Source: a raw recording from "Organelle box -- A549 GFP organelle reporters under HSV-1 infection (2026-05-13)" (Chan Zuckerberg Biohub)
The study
Live A549 human lung adenocarcinoma cells, each well carrying one GFP-tagged organelle marker, are filmed uninfected or infected with mCherry-tagged herpes simplex virus 1 (HSV-1) at MOI 3 on a spinning-disk confocal.

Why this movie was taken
It is one of 16 infected fields (well B2) with this marker; 9 uninfected fields (well A2) serve as control. It was not chosen for what it shows. Four panels of one field: top left, GFP-GOLGA2 (Golgi apparatus marker), maximum projection that may not span the cells' whole depth; top right, label-free phase reconstructed from brightfield, one plane; bottom left, the virus's mCherry, which fills infected cells, one plane; bottom right, Hoechst (DNA), one plane. Eight frames at 0, 3, 6, 9, 12, 15, 18 and 21 h after virus was added; 0.352 µm per pixel. Cells can move, divide or detach unseen between frames. Fluorescence has fixed contrast, gamma 0.7, and the brightest parts can saturate. Bleaching, drift and focus are uncorrected. Fields of one well may overlap and are not independent replicates.

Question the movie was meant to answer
Do the GOLGA2 signal, cell shape, nuclei and viral mCherry change over 21 h after virus addition, and if so when and in which cells?

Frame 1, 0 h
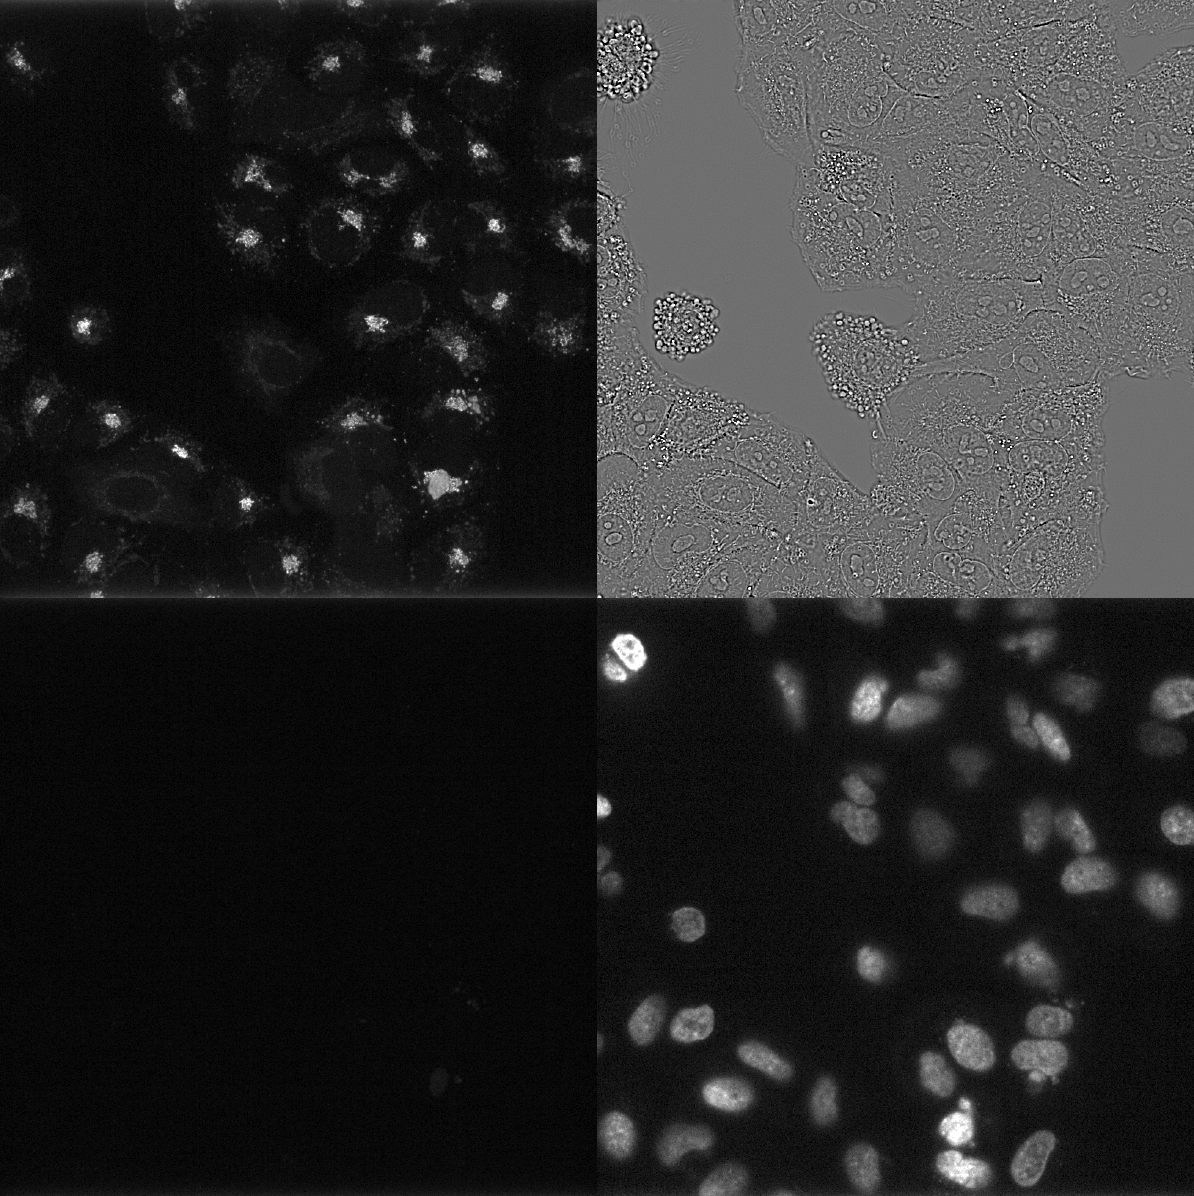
A549 lung epithelial cells sort and modify secretory cargo in the Golgi, whose stacks dynein normally gathers along microtubules beside the nucleus and links into a ribbon. GOLGA2 (GM130) is a cis-Golgi matrix protein that helps tether incoming vesicles and maintain that ribbon, so its GFP tag reports Golgi architecture. HSV-1 replicates its DNA in the nucleus, sends its glycoproteins through the Golgi, and acquires its final envelope from trans-Golgi or endosomal membranes. In other work the Golgi often fragments late in infection. The experiment asks whether that happens here, and whether it follows viral mCherry expression cell by cell.

For now the cells look essentially pre-infection. Most keep a compact GOLGA2 cluster against one side of the nucleus, and they lie flat in cohesive sheets, with oval nuclei and visible nucleoli. A few show only weak, diffuse perinuclear GOLGA2, probably reflecting uneven reporter expression. Viral mCherry is essentially absent, as expected before viral genes are expressed. The faintest patch lies within an unusually bright GOLGA2 mass and also shows in the Hoechst channel, so an autofluorescent inclusion or swallowed debris is likelier than infection; equally bright Golgi in uninfected fields give no mCherry, which argues against GFP bleed-through. A few cells are already rounded and blebbed, one with bright, condensed DNA, and some nuclei are lobed or fragmented. This baseline stress or death is too early to attribute to the virus.

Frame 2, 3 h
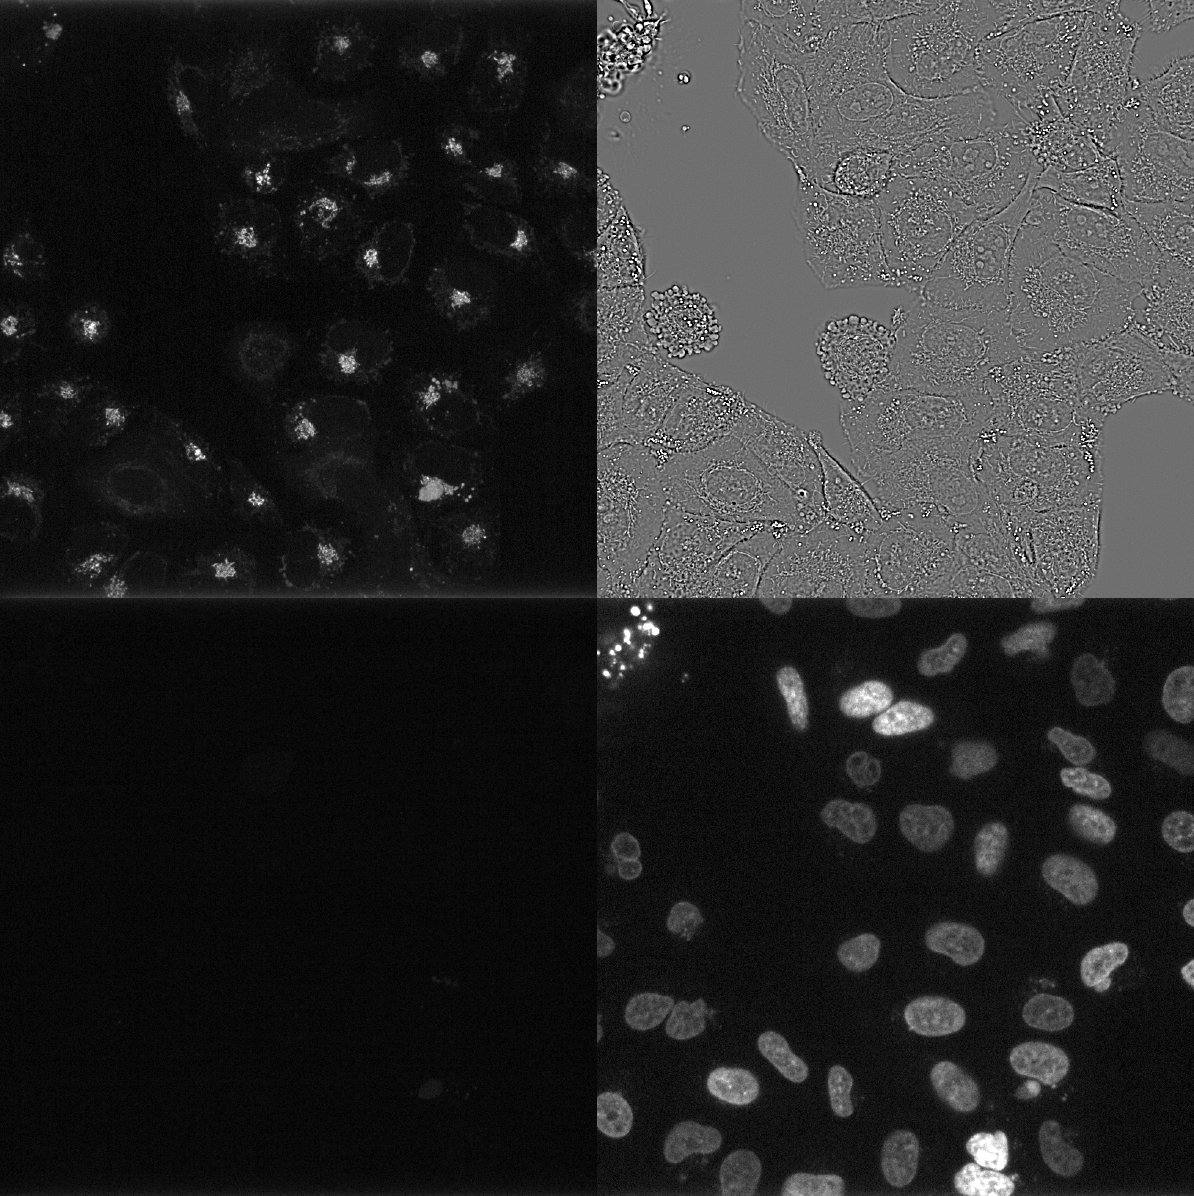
HSV-1 expression is only just emerging at 3 h. One newly rounded cell at the sheet edge is evenly filled by mCherry slightly above background, which it lacked at 0 h, and its dim nucleus already shows dark voids, perhaps early replication compartments or prominent nucleoli. Its Golgi is still compact. A flat cell at the edge of the field may be positive too, but is fainter still. The other cells remain below detection; in Vero cells replication compartments start merging into larger ones around 4 h (PMC6832731), and mCherry needs time to be made and to mature. The faint patch in the unusually bright GOLGA2 mass persists without brightening, which still favours an autofluorescent body.

Most cells keep their Golgi gathered beside the nucleus even as they shift position within the sheet, so dynein-based Golgi positioning probably still works. Nuclei look crisper, probably from a focus change rather than chromatin remodelling.

The clearest event is death: the rounded cell with condensed DNA at 0 h now has its DNA broken into bright globules, consistent with late apoptosis. Having been condensed at 0 h, it was probably dying independently of viral replication. Two other blebbed cells retain intact nuclei, one with a compact Golgi and one with the weak, diffuse GOLGA2 it had at 0 h, so blebbing alone does not mark death.

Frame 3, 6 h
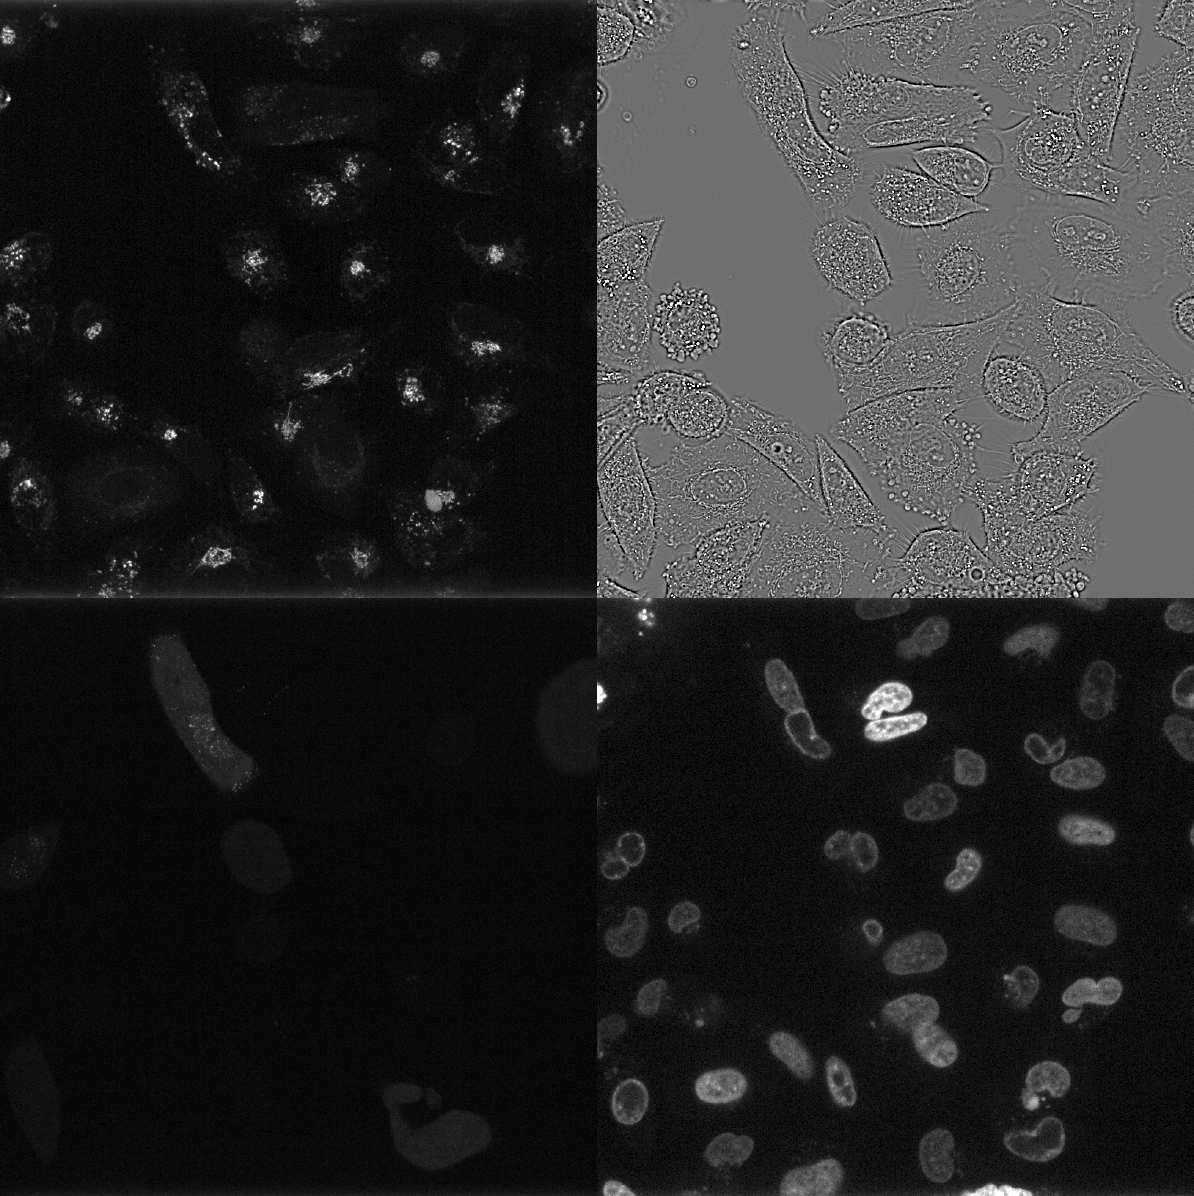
HSV-1 has now moved into clear viral gene expression, and chromatin and Golgi are changing in the same cells. Viral mCherry fills several cells, about a quarter of the nuclei in view, brightest in an elongated cell at the sheet edge, but many neighbours remain dark. At MOI 3 most cells should have received virus, so this probably reflects staggered expression.

The elongated cell has probably formed by fusion. At 3 h a flat, dark cell lay there beside the rounded, faintly positive one; the rounded cell is gone, and one outline filled by mCherry to both ends holds two nuclei, one hollow and one still evenly stained. A cell at the edge of the field likewise now shares mCherry around one hollow and one even nucleus, where two cells with different GOLGA2 levels lay before. HSV-1 glycoproteins can drive such fusion, though overlap is possible.

Elsewhere too, Hoechst outlines hollow nuclei in mCherry-positive cells. In other work, expanding viral replication compartments push host chromatin to the rim (PMC6832731), the likeliest reading here; evenly stained neighbours in the same plane argue against focus alone.

GOLGA2 is scattered along the elongated cell and loosened around the nucleus in others, whereas most mCherry-dark cells keep compact clusters. One positive cell still has a gathered Golgi, so detectable expression need not coincide with dispersal.

The sheet is opening as cells narrow, round up and trail retraction fibres. Some mCherry-dark cells do this too, so early infection or general stress could explain it.

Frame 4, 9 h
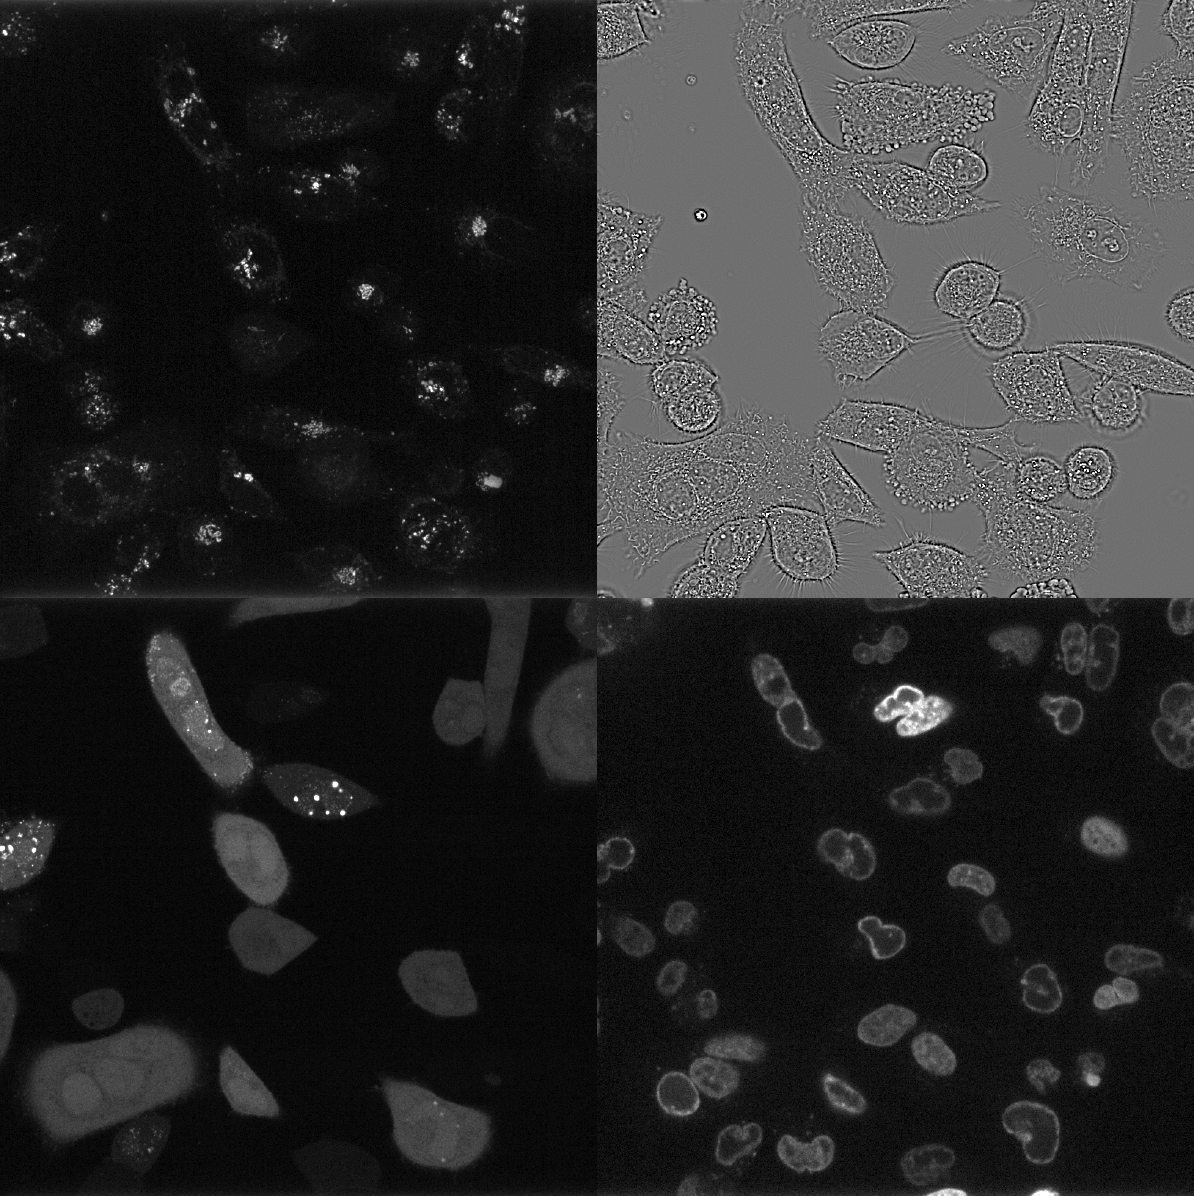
Viral expression has both intensified and spread to more cells: those positive at 6 h are brighter, and many formerly dark neighbours now contain mCherry. Two cells carry large bright mCherry puncta, perhaps aggregates or lysosomal deposits.

The broad mCherry-filled cell near the bottom encloses three nuclei, one hollow and richer in mCherry beside two more evenly stained ones. At 6 h an infected cell with a hollow nucleus lay there beside two dark, single-nucleus cells, a broad one with weak GOLGA2 and a narrow one with a compact Golgi; the merged cell now carries both the weak network and brighter puncta. It has therefore probably formed by fusion, as HSV-1 entry glycoproteins can drive, although overlap is not excluded.

Hollow nuclei are now common in positive cells, consistent with expanding replication compartments, though a barely positive cell with very bright DNA also shows marginated chromatin. GOLGA2 is scattered or loosened in many positive cells, but remains partly gathered in the spindle-shaped punctate one.

Several newly rounded cells are mCherry-dark, and at least one keeps a compact Golgi, so rounding does not simply track visible viral expression.

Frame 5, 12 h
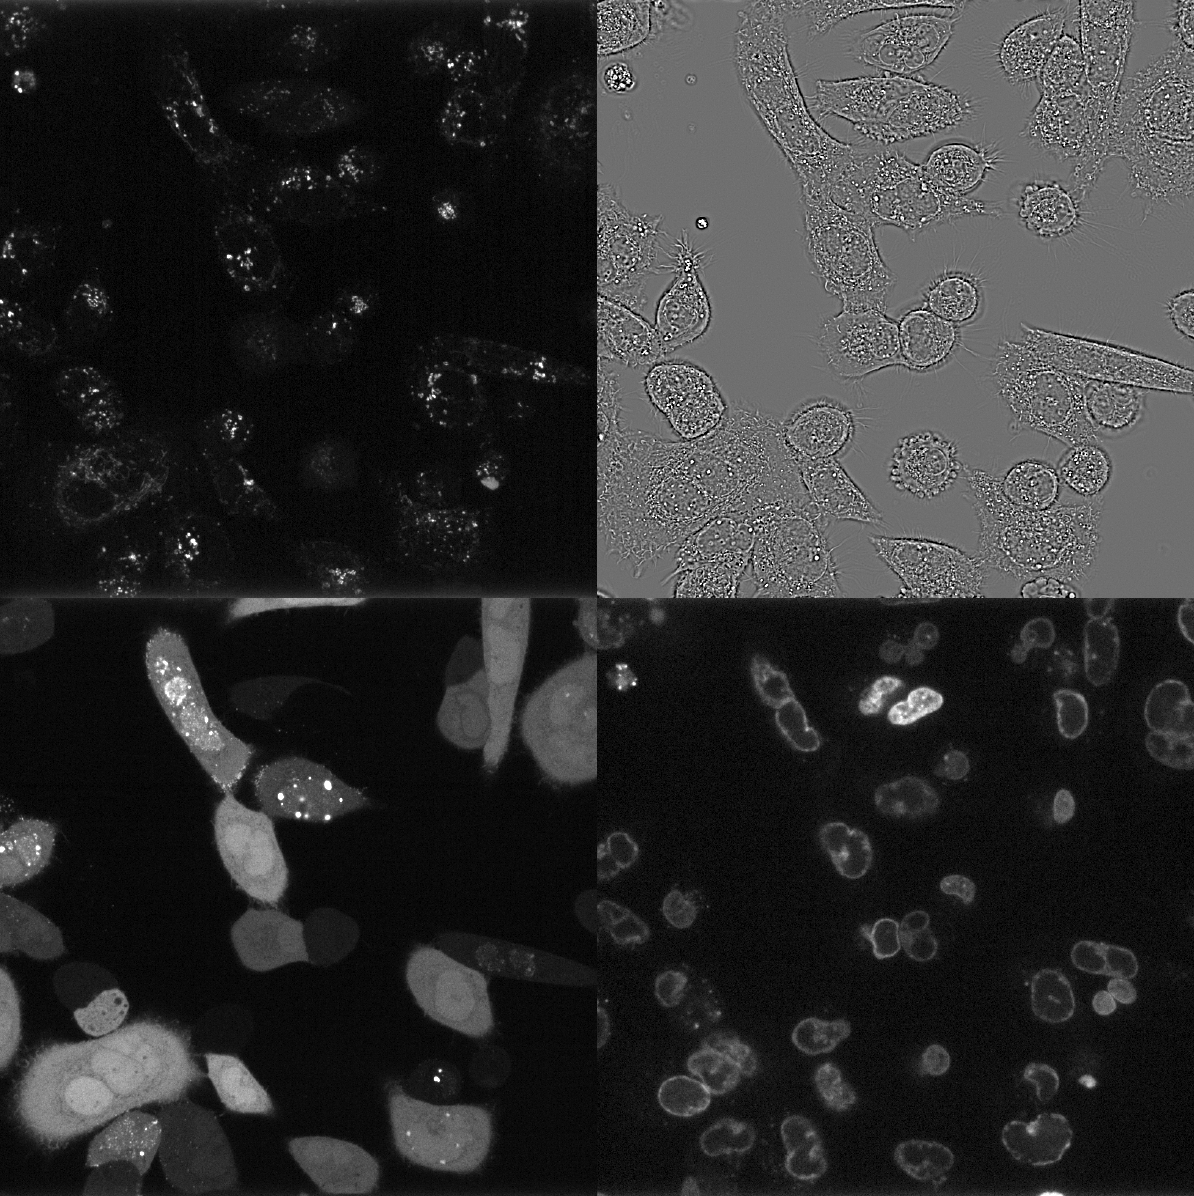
HSV-1 gene expression keeps building: mCherry brightens in nearly all positive cells, and several formerly dark ones are now faintly positive. In many of these cells the nucleus now outshines the cytoplasm, probably because mCherry enters nuclei enlarged by replication compartments. All three nuclei in the broad cell do so, and they have drawn closer, which strengthens the syncytium reading without proving it.

The long cell at the right edge is informative. Its Golgi cluster has spread along the cell and its nucleus is hollow, though its mCherry is weak, so host remodelling need not await strong reporter signal.

Conversely, two flat mCherry-dark cells have rounded and blebbed with smaller, unhollowed nuclei. One keeps a compact Golgi, so stress or early, undetected infection remains possible.

A small rounded cell has become strongly mCherry-positive and vacuolated. Its nucleus, a small ring at 9 h, is now only a blurred haze with DNA specks. Some specks were already there at 6 h, before the ring was seen, so the nucleus may be out of the imaged plane rather than destroyed, and death is not established. Its sharp boundary with a dim neighbour argues against fusion there.

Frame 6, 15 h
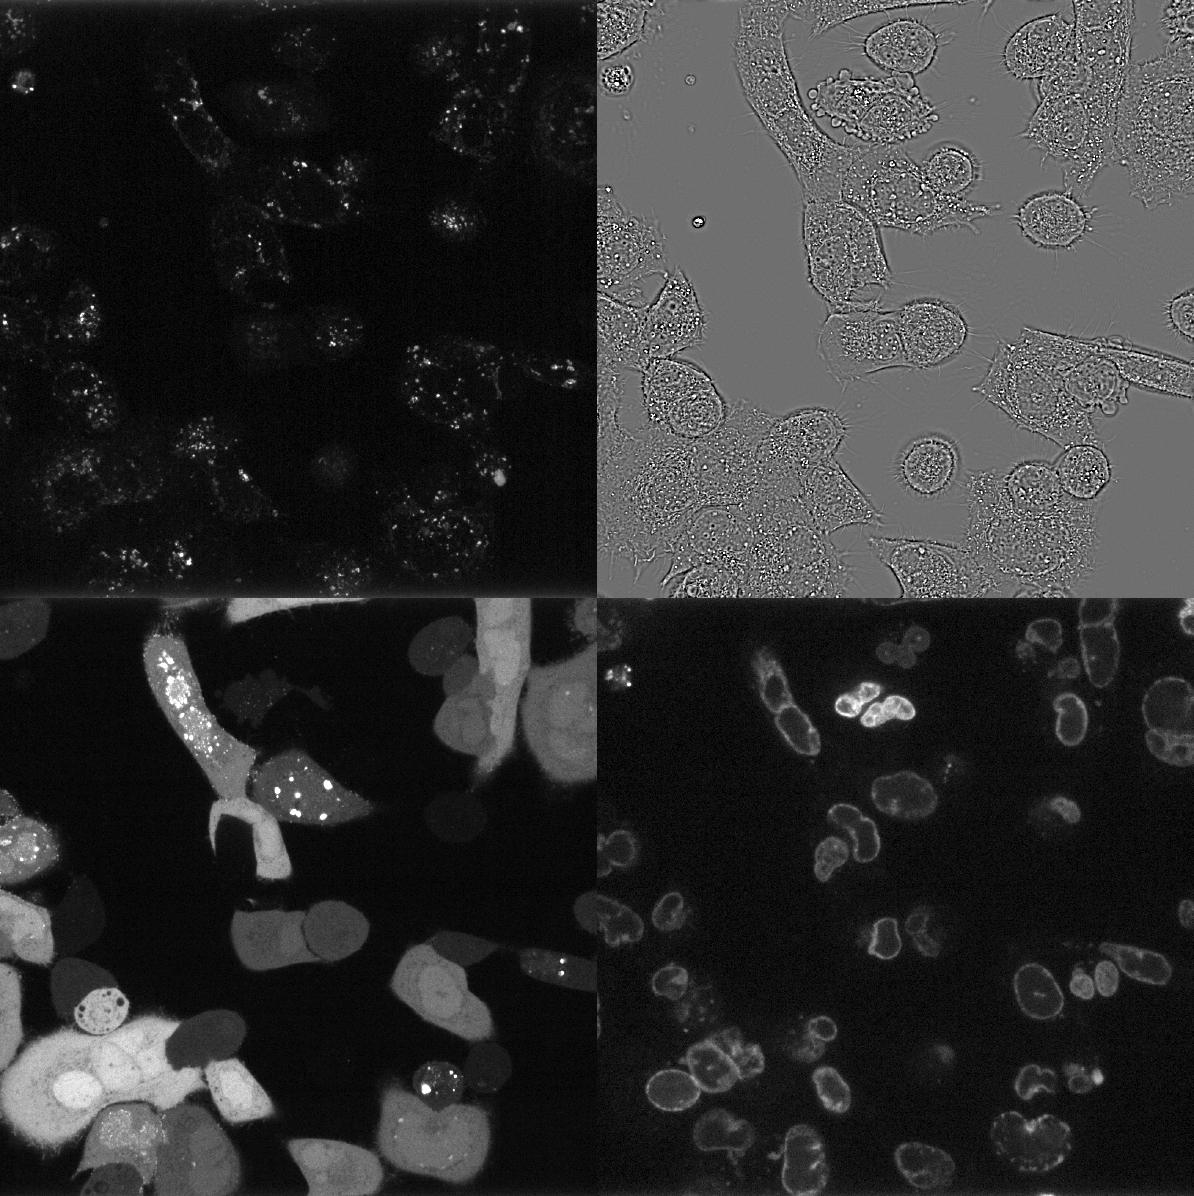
Viral expression is still recruiting late cells while early ones advance. The round cell beside the wedge-shaped one now nearly matches its mCherry, and a blebbed, rounded cell that was dark at 12 h has smoothed, turned faintly positive and loosened its compact Golgi. In that cell rounding preceded detectable expression, so early infection becomes likelier than stress alone. Another blebbed cell also smoothed while staying nearly dark, so blebbing can reverse.

The blebbed spindle with very bright DNA appears to be two closely overlapping cells, since mCherry fills only the part around one of its two nuclei and stops at a sharp edge. Both nuclei have become lobed with hollow centres, including the one in the nearly dark part. That fits marginated chromatin at least as well as a death programme, and suggests nuclear remodelling can precede visible mCherry.

An mCherry-filled cell now wraps around a dark one, probably a rounded neighbour that moved in and spread. Their sharp border argues against fusion.

In the broad multinucleate cell, GOLGA2 has faded from a perinuclear network to sparser puncta, many still around the nuclei, consistent with further Golgi dispersal. In another large positive cell, rim chromatin has become more beaded, perhaps as replication compartments press outward.

